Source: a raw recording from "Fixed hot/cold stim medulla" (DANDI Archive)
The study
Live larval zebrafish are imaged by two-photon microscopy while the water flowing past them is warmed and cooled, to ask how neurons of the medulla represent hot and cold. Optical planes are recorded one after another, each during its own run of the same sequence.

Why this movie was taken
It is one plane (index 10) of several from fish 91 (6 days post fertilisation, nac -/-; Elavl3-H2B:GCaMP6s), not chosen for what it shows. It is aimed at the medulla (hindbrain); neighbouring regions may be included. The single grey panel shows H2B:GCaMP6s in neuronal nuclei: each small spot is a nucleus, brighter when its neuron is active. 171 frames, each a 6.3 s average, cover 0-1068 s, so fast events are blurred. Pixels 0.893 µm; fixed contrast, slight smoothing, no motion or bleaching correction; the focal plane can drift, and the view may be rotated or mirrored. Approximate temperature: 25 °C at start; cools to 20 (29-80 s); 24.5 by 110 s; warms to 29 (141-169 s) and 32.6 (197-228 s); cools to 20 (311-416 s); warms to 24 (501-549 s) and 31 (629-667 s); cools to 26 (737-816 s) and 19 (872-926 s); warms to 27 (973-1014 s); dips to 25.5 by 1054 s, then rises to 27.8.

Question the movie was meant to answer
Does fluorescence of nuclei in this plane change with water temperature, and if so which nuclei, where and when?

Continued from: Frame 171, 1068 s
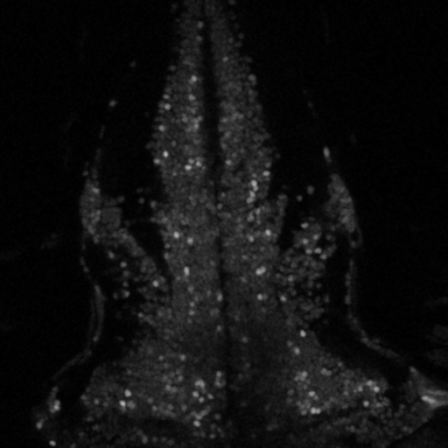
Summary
Hindbrain neurons probably receive temperature signals from skin sensory neurons through relays; nuclear GCaMP6s reports their spiking slowly. In this fish cooling was the most reliable drive. During three descents to about 20 °C (38-75, 339-415 and 886-917 s), neurons in both wide-end flanks, the lateral clusters, the mid-hindbrain and a paramedian medullary column brightened while most neighbours stayed dim. A slower descent that stopped near 26 °C (766-804 s) evoked only a weak wide-end response. The wide end led the mid-hindbrain by several seconds in the first two descents, but hardly in the last. Activity adapted after cooling ended, even as the water drifted slightly colder (416-503 s), and fell quickly on rewarming (82-94, 503-521, 974-986 s), while the water was still cool. These circuits therefore seem to combine falling temperature, absolute cold and cold relative to recent history.

Warming instead came with brief, broad discharges (157, 214, 540, 999 s), probably linked to struggles or swims. Sustained heat left most nuclei dim, apart from a few candidate cells.

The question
Yes for cooling, in territories rather than most single cells. The groups named above brighten at 38-75, 339-415 and 886-917 s and dim on rewarming. Unequal activity at matching temperatures (57 versus 94 s) and onset near 29 °C (339 s) argue against a fixed cold threshold. Rate and absolute cold both seem to matter: near 25.7 °C the faster second descent (364 s, about 0.12 °C per second) had recruited more wide-end tissue than the slower third (817 s, 0.07), whereas the last descent, only slightly faster (0.09) but reaching 19 °C, drove a far larger response. Recent history was not matched, so this is suggestive. Broad heat tuning is not supported. Candidate warm cells are few: a paramedian medullary group bright mostly above about 26-27 °C (188-207, 264-346, 697-729, 754-779 and 1024-1043 s), mid-hindbrain neurons on the same side bright in both long hot periods (289-320, 679-729 s), and a wide-end pair active at each rewarming from the cold (94-113, 521-534, 986-999 s). Plane shifts hide some of these cells at times, so their tuning needs motion-corrected confirmation.

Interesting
1. One paramedian medullary column rises with cooling; its counterpart across the midline also rises, but reaches half of its maximum about 8-20 s later and peaks later (82, 421-427, 930-936 s). This could mean a colder threshold, delayed input, crossed inhibition or a tilted section. I am fairly sure of the lag, not the mechanism. Volumetric imaging across fish, then silencing one column, would test it.

2. Rewarming shuts off cold-associated activity faster than adaptation does, within about 12-20 s, three times, and each time a tight wide-end pair lights up. Warming may withdraw sensory drive, recruit inhibition or release the pair from it. I am fairly sure of the drop and of the pair's recurrence, unsure of the cause. Imaging trigeminal inputs and inhibitory neurons together, with small warming steps from different baselines, would separate these.

3. Broad discharges cluster in warming phases, some lopsided with smeared nuclei (214, 999 s), one nearly symmetric in the medulla (540 s). At two other depths of the same fish, recorded in separate runs, abrupt brightenings came at similar stages of the sequence, so warming probably helps trigger them. A link to movement is likely but unproven; tail recording, repeated during paralysis with fictive swimming, would test it.

